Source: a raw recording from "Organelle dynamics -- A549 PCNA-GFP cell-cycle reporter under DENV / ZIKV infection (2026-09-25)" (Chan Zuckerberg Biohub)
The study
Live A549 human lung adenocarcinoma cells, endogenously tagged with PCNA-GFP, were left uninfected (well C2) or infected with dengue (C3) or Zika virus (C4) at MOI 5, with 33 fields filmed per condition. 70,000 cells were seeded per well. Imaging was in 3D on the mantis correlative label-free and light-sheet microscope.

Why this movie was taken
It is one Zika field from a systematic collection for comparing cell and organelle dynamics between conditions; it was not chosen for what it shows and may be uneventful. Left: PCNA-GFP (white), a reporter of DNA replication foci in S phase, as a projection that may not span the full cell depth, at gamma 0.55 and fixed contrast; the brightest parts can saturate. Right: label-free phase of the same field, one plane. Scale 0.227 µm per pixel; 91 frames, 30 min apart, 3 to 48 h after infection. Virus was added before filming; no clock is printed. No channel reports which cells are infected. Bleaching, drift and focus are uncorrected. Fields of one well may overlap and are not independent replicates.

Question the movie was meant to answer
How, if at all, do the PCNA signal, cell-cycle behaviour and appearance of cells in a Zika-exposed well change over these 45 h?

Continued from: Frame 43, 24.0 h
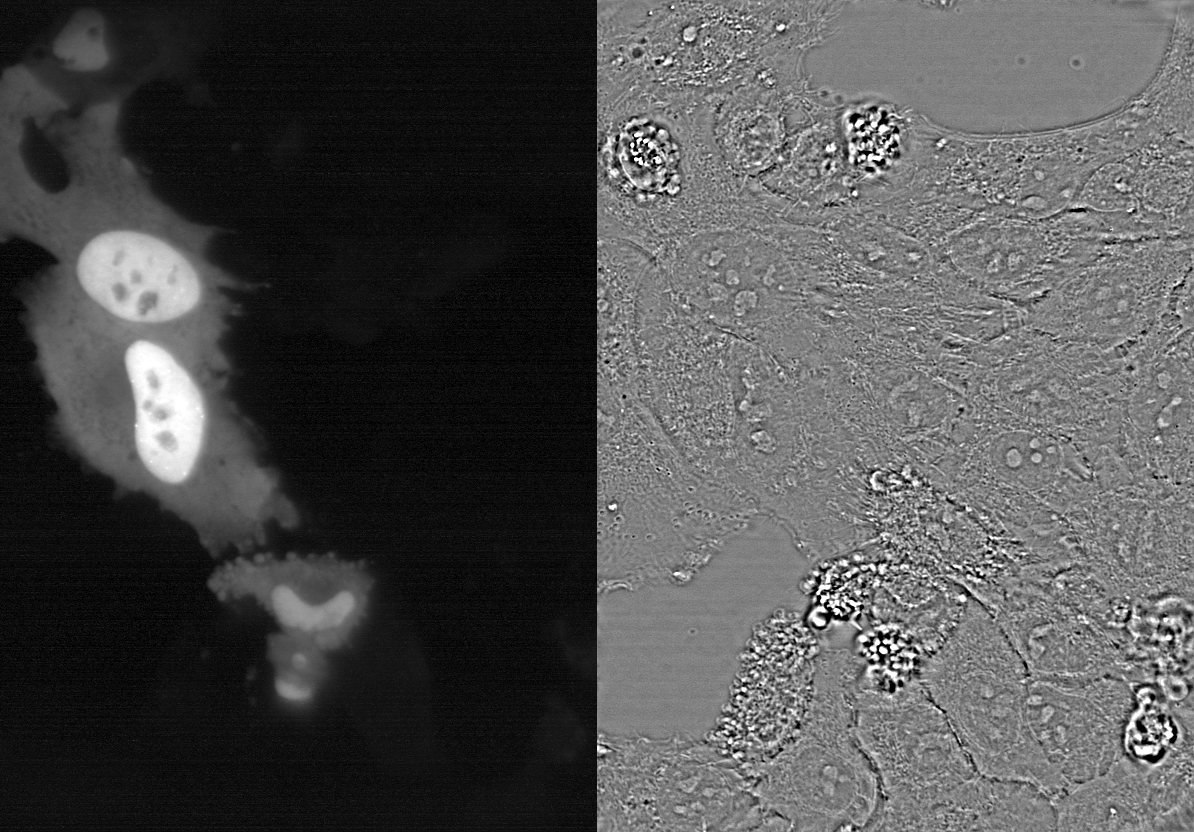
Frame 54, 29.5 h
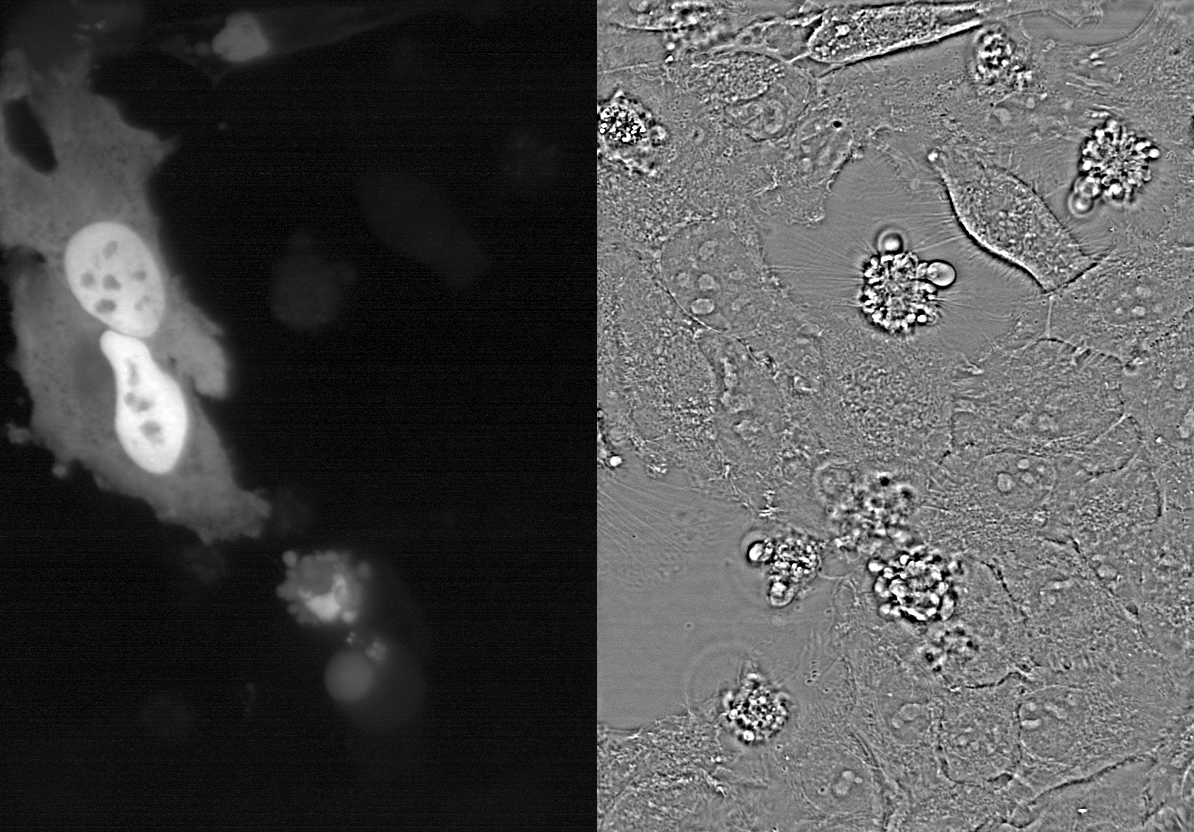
Cell death now spreads beyond the first cluster while other cells still divide. The first daughter of the lower labelled cell is a compact, PCNA-bright body by 25.0 h, then dims and swells into a pale sphere from 27.5 h, suggesting late membrane failure and leakage after apoptosis (secondary necrosis). Its sister stays contracted around the PCNA-poor zone until 29.0 h, then collapses by 29.5 h into blebs with clumped PCNA, about 14 h after division.

A granular neighbour beside the daughters is a blebbed mass by 24.5 h, and the granular cell at the lower free edge by 25.0 h; neither respreads. By 29.0 h at least two cells in the upper sheet become blebbed masses, one on retraction fibres in a newly opened gap. This late rise fits Zika cytopathic effect.

Unlabelled cells meanwhile round with apparent chromosome plates at 24.5 h and 28.0 h, each site becoming two cells within half an hour, so mitosis is not blocked across the sheet.

The upper labelled cell remains undivided about 15 h after losing its foci, now favouring G2 arrest. The middle cell's last puncta fade; its bent nucleus borders a PCNA-poor zone, perhaps like the dying sister's.

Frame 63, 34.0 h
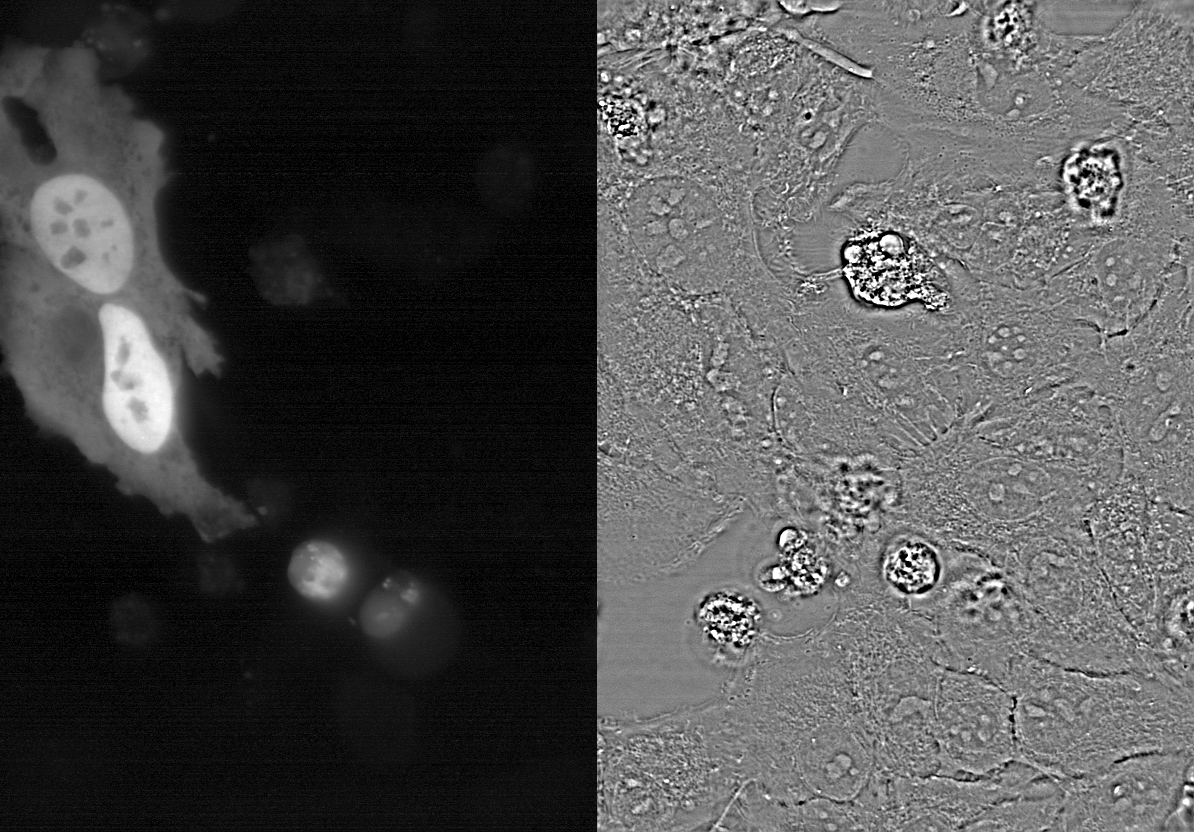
The surviving sheet now repairs the gaps left by dying cells, and it still divides. By 30.0 h the tapered cell beside the upper gap has flattened, so its narrow shape was not early death, and by 31.0 h neighbours have spread beneath or around the blebbed mass, probably by lamellipodial crawling into freed substrate. A cell bordering the gap rounds at 30.0 h and has become two small nucleated daughters by 30.5 h, which flatten by 31.0 h. The blebbed mass and the one nearby become more compact without respreading, supporting death.

The second daughter loses its blebs and becomes a smooth sphere with patchy PCNA by 31.0 h, resembling its dead sister. A weakly labelled, elongated cell at the upper edge contracts between 30.0 and 32.0 h, apparently leaving a granular, dim body, probably another death. New losses are few in these hours.

The upper labelled cell remains undivided about 20 h after losing its foci, strengthening the case for G2 arrest. The middle, now focus-free and also probably in G2, keeps its PCNA-poor zone without collapsing, so that feature does not signal imminent death.

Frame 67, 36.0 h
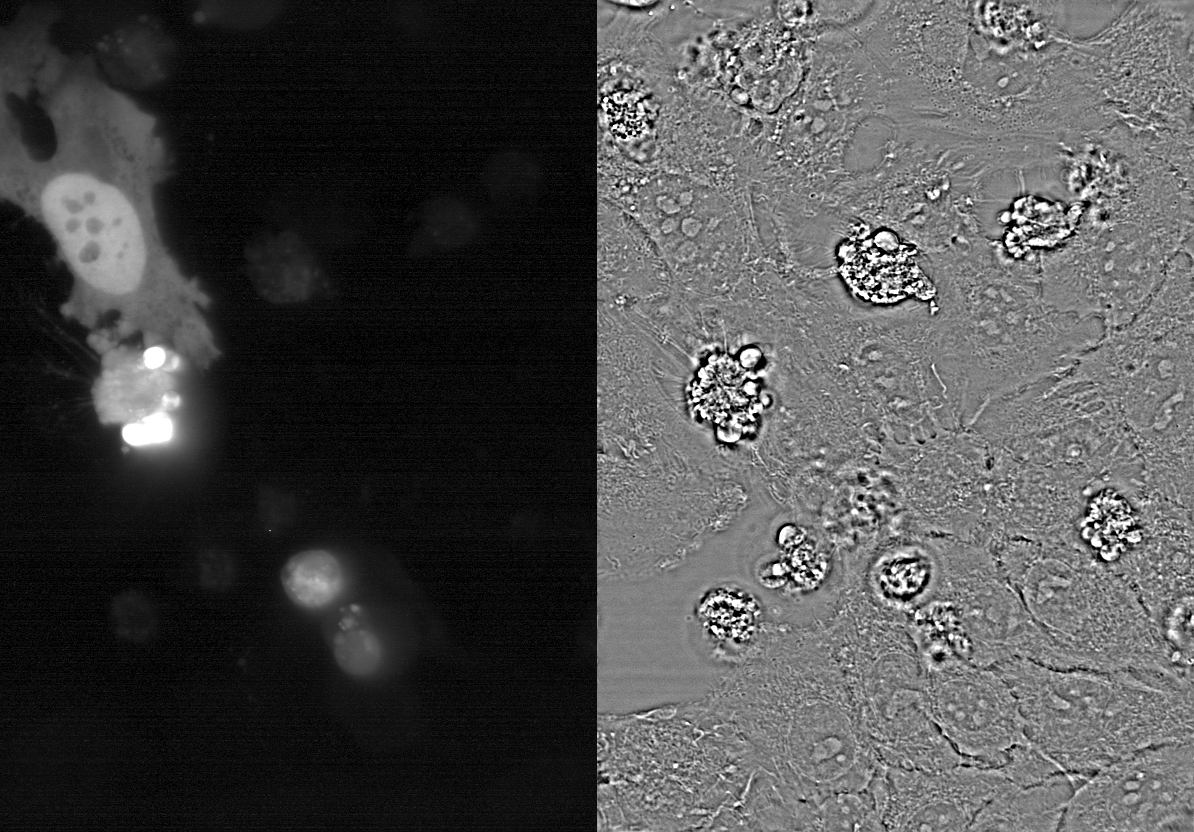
Cell death picks up again. The middle labelled cell is still spread at 35.0 h, but by 35.5 h it has collapsed into blebs on retraction fibres. Its PCNA gathers into intensely bright bodies at one side, suggesting nuclear condensation and fragmentation. Entry into mitosis from G2 would instead spread PCNA through a rounded cell, so apoptosis is more likely. It retained its PCNA-poor zone until collapse, as the dead sister did, but two cells cannot establish a link.

Two unlabelled cells in the right-hand sheet also become persistent blebbed masses, by 34.5 and 35.0 h, and a granular cell at the upper edge is blebbing. A central unlabelled cell behaves differently: at 35.5 h it rounds smoothly on retraction fibres with a ring of condensed texture and no nucleoli, and by 36.0 h it is flat again, so it has probably entered and left mitosis rather than begun to die.

The upper labelled cell stays spread and undivided about 22 h after losing its foci. This clustering of deaths fits Zika cytopathic effect.

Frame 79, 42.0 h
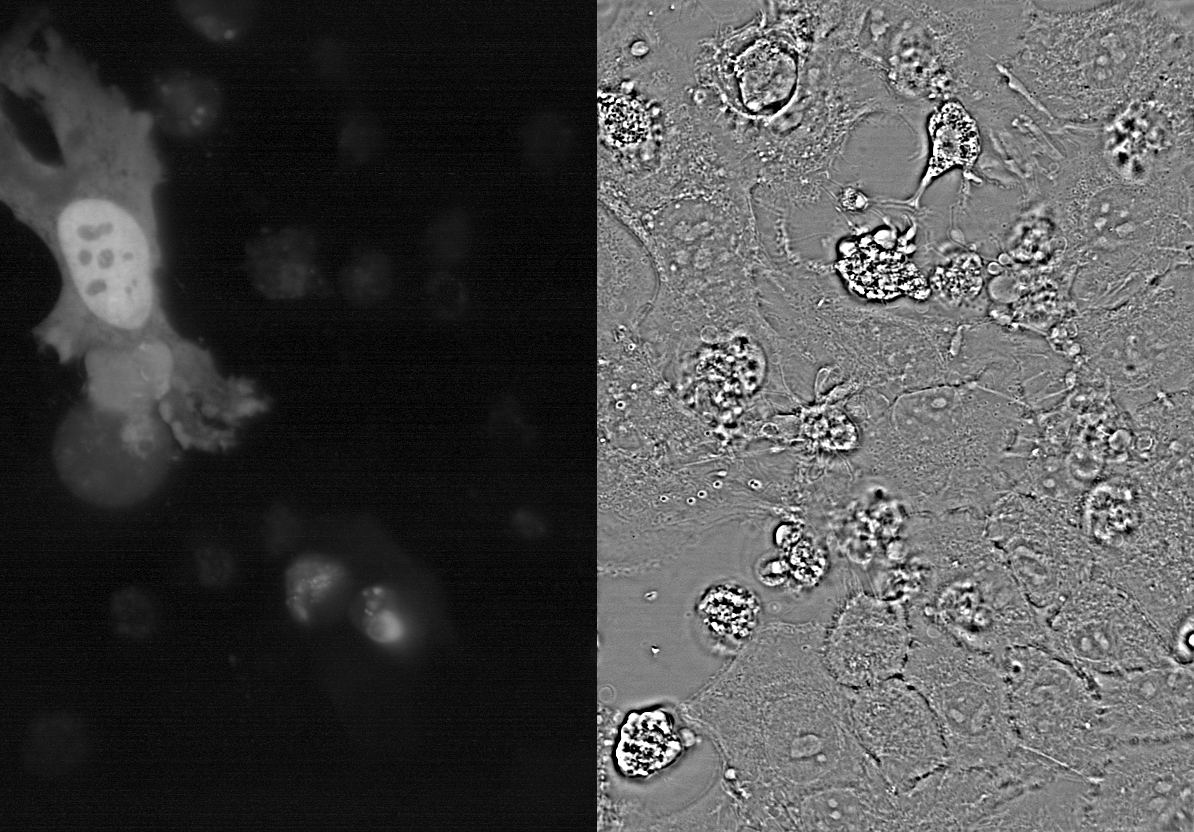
Death and division now run side by side. The middle labelled cell passes from apoptosis into probable secondary necrosis. Its intensely PCNA-bright bodies fade by 37.0 h, and by 37.5 h smooth spheres balloon out. The largest widens from about 14 to 26 µm by 41.5 h while its PCNA dims about fourfold, consistent with water entry diluting PCNA, plus leakage or bleaching. One dead daughter turns from a smooth sphere into granular PCNA remnants by 37.0 h, suggesting membrane rupture.

Cells keep collapsing: one right of the upper gap by 37.5 h, one beside the gap by 38.5 h, one at the lower free edge by 39.5 h and one on the right by 40.0 h. The second remains tapered on tethers, so its death is less certain.

Yet unlabelled cells round with chromosome plates at 37.5, 38.5 and 41.5 h in the lower sheet, and each becomes two cells within half an hour. Mitosis therefore still works at least 38 h after virus addition.

The upper labelled cell remains undivided about 28 h after losing its foci, favouring lasting G2 arrest, yet it is motile: at 42.0 h a PCNA-filled ruffle extends past the corpse. The frilled body it overlaps is probably an unlabelled neighbour that contracted there at 41.5 h.

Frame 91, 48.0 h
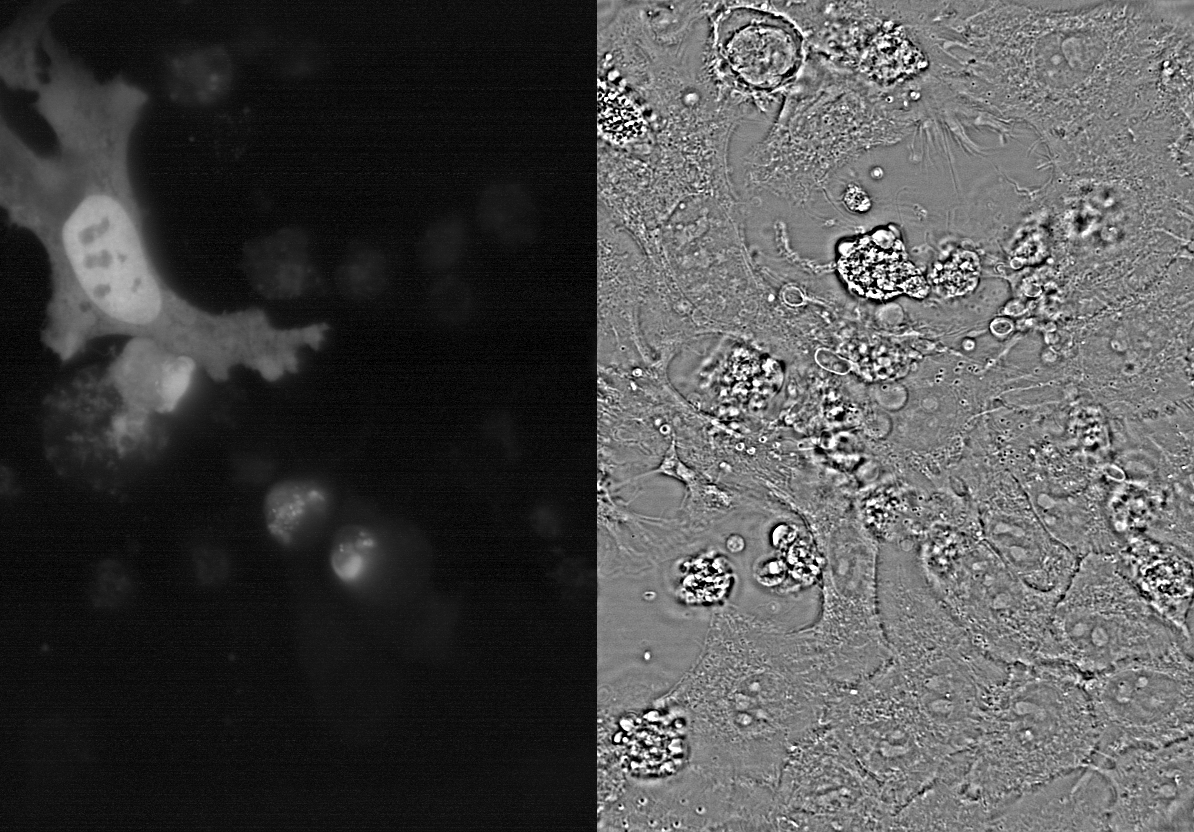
The dead cells finish breaking down while survivors keep crawling. The middle cell's ballooned corpse, already speckled at 42.0 h, loses its diffuse PCNA by 44.0 h and leaves granular remnants, fitting membrane rupture after secondary necrosis. The tapered cell by the upper gap lets go of its tethers and is a granular, blebbed mass by 47.0 h, making its death more likely. A cell at the right becomes a blebbed mass by 43.5 h, and a central cell collapses into a spiky mass by 44.0 h; neither respreads. A cell beside the lower gap retracts from 45.0 h, leaving fibres; its fate is unclear.

The upper labelled cell stays undivided about 34 h after losing its foci, with uniform PCNA and clear nucleoli, so it ends probably arrested in G2. Its ruffle turns away by 44.0 h while the frilled body stays and blebs, as expected of a dying unlabelled neighbour, and by 48.0 h the ruffle is a broad lamella.

Much of the lower sheet survives, and one of its cells contracts without nucleoli at 46.0 h and is flat again by 46.5 h, probably another mitosis. Late loss and one long arrest are compatible with Zika, but the labelled arrest does not describe every cell.

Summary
PCNA clamps mark DNA synthesis, so their foci followed three labelled A549 cells through S phase. The lower cell went from early-S patches at 3 h through fine grain to bright late-S clumps, lost its foci by 13.0 h and divided at 15.0–15.5 h. Its daughters never showed S-phase foci and collapsed at 23.5 and 29.5 h. The upper cell lost its foci by about 14 h but stayed spread and undivided to 48 h, probably in G2. The middle cell's last puncta faded by about 29.5 h, and it died without dividing at 35.5 h.

Unlabelled cells spread, merged their islands and divided throughout: anaphase at 10.0 and 13.0 h, chromosome plates or paired daughters at 23.5–24.5, 28.0, 30.0–30.5, 37.5, 38.5 and 41.5 h, and probably 46.0 h. Persistent blebbed collapses accumulated from 18–24 h to the end. PCNA condensed in dying labelled cells, then dimmed as corpses ballooned and apparently ruptured, consistent with apoptosis followed by secondary necrosis. Survivors crawled into gaps, and much of the lower sheet was still flat at 48 h.

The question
The movie with its control fields gives a partial answer. Early S phase and mitosis were not visibly blocked. Later, death rose: strongly textured, blebbed material covered about 1% of this field at 3 h and 8% at 48 h. Two other Zika fields ended at 6–7%, whereas three uninfected fields ended at 0.2–2.8%, the highest including droplet-filled living cells, and filled in as sheets. Death is therefore associated with the Zika well, but one well per condition, fields that may overlap and no infection marker prevent firm attribution. At lower MOI, wild-type A549 cells resisted Zika killing for six days (PMC7349056), so dose or strain may matter. Cell-cycle effects were uneven: unlabelled cells kept dividing while labelled ones stalled or died.

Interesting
1. The upper cell stayed undivided about 34 h after losing its foci; the lower divided after about 2 h, and four uninfected cells followed did so within about 1.5 to 5 h. A cell in another Zika field also stayed undivided for about 15 h after S phase. This suggests lasting G2 arrest or exit with replicated DNA. However, the upper and middle cells already had unusually bright cytoplasmic PCNA at 3 h, and a similarly bright cell in a third Zika field was undivided from 3 h until it died near 35 h, so a pre-existing state could contribute. Staining for Zika NS3, cyclin B1, p21 and γH2AX, with DNA content, would test it.

2. Nuclei of one daughter (18.0–29.0 h) and the middle cell (24–35 h) bent around PCNA-poor zones. Flaviviruses gather ER into perinuclear replication compartments (PMC10754076), and strongly curved nuclei recur in another Zika field. Vacuoles or overlapping cells remain possible, and uninfected nuclei can also be lobed. Confidence is low to moderate. Correlative dsRNA, NS3 and ER imaging would distinguish them.

3. Sister cells died about 8 and 14 h after division without visible S phase. Daughters in one uninfected field began replicating 6–9 h after division, so only the second was clearly late. They may have shared stress or viral load, or died independently. Tracking many sister pairs with caspase and infection reporters would test it.

